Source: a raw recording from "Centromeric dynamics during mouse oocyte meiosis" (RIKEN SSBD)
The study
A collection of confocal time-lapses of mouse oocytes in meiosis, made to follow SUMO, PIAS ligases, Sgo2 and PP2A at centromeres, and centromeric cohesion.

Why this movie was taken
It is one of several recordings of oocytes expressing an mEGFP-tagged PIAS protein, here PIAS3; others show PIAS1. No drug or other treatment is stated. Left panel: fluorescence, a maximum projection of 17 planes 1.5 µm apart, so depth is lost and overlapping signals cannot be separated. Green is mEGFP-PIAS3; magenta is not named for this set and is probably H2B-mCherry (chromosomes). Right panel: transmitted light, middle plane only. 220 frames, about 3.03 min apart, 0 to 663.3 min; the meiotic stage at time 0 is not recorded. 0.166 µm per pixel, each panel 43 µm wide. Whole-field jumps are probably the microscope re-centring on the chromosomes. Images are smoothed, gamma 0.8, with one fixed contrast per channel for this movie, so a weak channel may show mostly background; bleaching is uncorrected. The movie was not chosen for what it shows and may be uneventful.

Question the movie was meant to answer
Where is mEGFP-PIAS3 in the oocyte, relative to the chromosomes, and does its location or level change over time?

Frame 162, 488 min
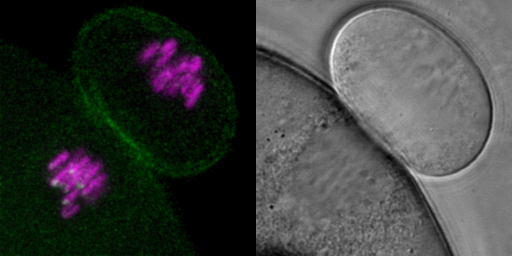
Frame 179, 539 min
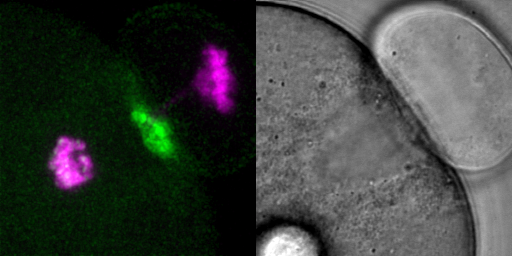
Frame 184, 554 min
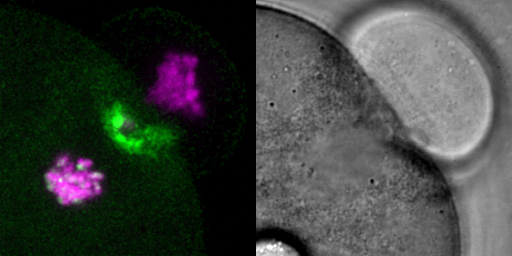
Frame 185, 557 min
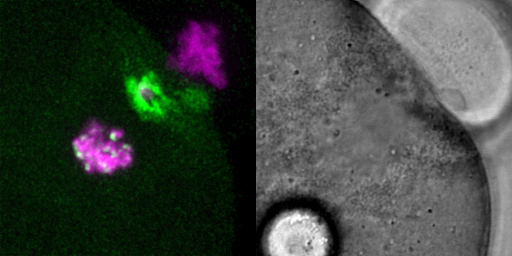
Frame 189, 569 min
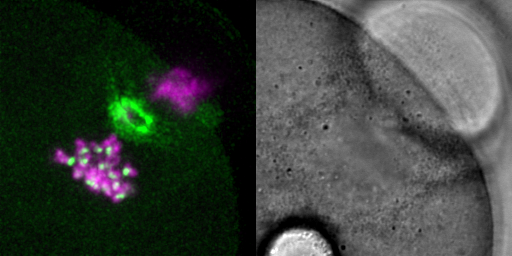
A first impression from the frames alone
Sister chromosome sets from one anaphase end up with opposite PIAS3 states. Seen: the polar body set carries a few faint foci at 482-485 min and loses them by about 500 min, while the oocyte set gains progressively brighter foci. The polar body's cytoplasm darkens to near background by about 515 min. Bleaching alone does not explain it, because the adjacent oocyte stays bright. Inference: two readings differ. Either the polar body runs out of PIAS3 (degradation, or capture at the bridge or cortex), or its centromeres lose the ability to bind it. The cytoplasm starts falling while cytokinesis is still under way, which would need fast local removal or a diffusion barrier. This may be a visible case of meiotic fate asymmetry in a SUMO ligase.

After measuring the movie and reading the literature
Polar body chromosomes lose PIAS while egg's gain
In the two dividing mouse eggs where it could be measured (one with PIAS3, one with PIAS1), both separating chromosome sets first carried dots of this SUMO-attaching enzyme, then the set discarded in the polar body lost them while the egg's set grew brighter; the cause is untested.

First, what is missing: no soluble-mEGFP control, no endogenous staining, no readable source paper, and only two divisions in which the effect can be measured. No cause is shown.

At the first meiotic division a mouse oocyte keeps one chromosome set and discards the other in a polar body. The first reader saw PIAS3, a SUMO ligase, brighten on the kept set and vanish from the discarded one. The pixels bear this out, in 2 of 2 measurable divisions: this PIAS3 oocyte and one PIAS1 oocyte.

In the main movie the sets separate between frames 158 and 159. For three frames the polar body set carries foci 11-13 units above its noise; the oocyte set already stands 23-38 above its own. The polar body signal then drops to 0-9 above noise, and reaches noise by about frames 172-175, later than the reader's 500 min, while oocyte foci keep rising. Polar body cytoplasm falls from 16 to 0-3 units after frame 162; oocyte cytoplasm stays at 22 and rises. Chromosome red in the polar body increases over frames 160-177, so it had not left the imaged depth. The maximum projection could produce the first cytoplasmic step, because the oocyte's thin edge reads 17-18 before division, but not the later fall. Clipping at the display floor hides how large that fall is.

PIAS1 movie L11 gives the better evidence for an equal start: polar body foci are first as bright as the oocyte's, then fall from 97 to 42 in 14 frames (about 42 min) while the oocyte's climb from 87 to 235. Red also falls late there, but the green/red ratio still drops from 0.68 to 0.36. No second PIAS3 oocyte divides; a third dividing oocyte (L12) has no measurable foci.

I favour loss of the polar body's free pool, at only 0.45. Against it, most focal signal in the main movie is gone while cytoplasm still reads 9-16, and no pool loss could be measured in L11. Loss of binding, or general loss of injected protein, remain open. Midbody capture is not required, since L11's midbody is faint.

The likely source, Ding et al. 2018, is cited elsewhere for PIAS and SUMO in post-anaphase cohesion, which fits the oocyte half; it may already show the rest. The nearest paper opened is the meiotic midbody cap study (PMC10654508), which reports nascent protein kept on the egg side. What remains is narrow: PIAS foci present on, then lost from, polar body chromosomes in two oocytes.

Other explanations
1) PB centromeres lose PIAS binding independently of supply (about 0.25). For: foci in L4 fade before the pool is lowest. Against: does not explain the pool falling.
2) Leaky or dying PB, or loss of any injected fusion there (about 0.15). For: the L4 PB is large and clear, and later breaks into lobes; no soluble control. Against: rim stays labelled, H2B stays on chromosomes, and L11's PB looks granular and less abnormal.
3) Capture at bridge or cortex (about 0.1). For: midbody green grows from frame 161 as the PB dims. Against: only a faint midbody patch in L11, where PB foci are still lost; projections allow no mass balance.
4) Depth, bleaching or projection alone (about 0.05). Against: red control in L4, green/red ratio in L11, bright adjacent oocyte. For: geometry explains the first cytoplasmic step in L4 and perhaps part of the late L11 fall.
5) Halted translation with ordinary turnover: a possible form of the pool-loss account. Against: nuclear PIAS3 in arrested L6 falls only 80 to 34 display units in about 600 min, bleaching included; different cell, stage and compartment, so weak evidence.

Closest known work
NEAREST OPENED: PMC10654508 (passages): a mouse oocyte meiotic midbody cap bounds nascent translation; new protein is on the egg side, absent on the PB side, and leaks as streaks when the cap is disrupted. Same: egg/PB protein asymmetry before abscission. Differs: nascent protein at the midbody, not PIAS, not centromeres, not loss of protein already in the PB. What is left as new against it: PIAS foci present on the PB set first and then lost, in 2 of 2 measurable divisions.
PMC12436617 (opened, passages): cites PIAS/SUMO for post-anaphase cohesion; no PB comparison of PIAS in the passages read.
PMC5222697, PMC6679583 (abstract openings only): SUMO/PIAS in C. elegans oocyte meiosis; no PB comparison there.
PMC11496499, PMC4616058 (abstract openings only): SUMOylation in mouse oocytes; no such asymmetry stated there.
Ding et al. 2018: not available, and may already show this.

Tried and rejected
Depth/focus as sole cause (red control; green/red ratio in L11); repeated frames; noise as the source of early PB foci (11-13 above ring noise in only three frames); PIAS1 L12 as a replicate; midbody capture as a necessary cause (faint in L11); late regain of PB foci (mostly rim overlap). Abandoned: fold loss of the pool (clipping at the floor); PB cytoplasm in L11 (ring includes space outside the cell). Corrected on re-check: my first version called the L4 sets similar at the start and the PB foci gone by frames 164-165; noise-corrected they start at about half, and a weak residue lasts to about 171-174.

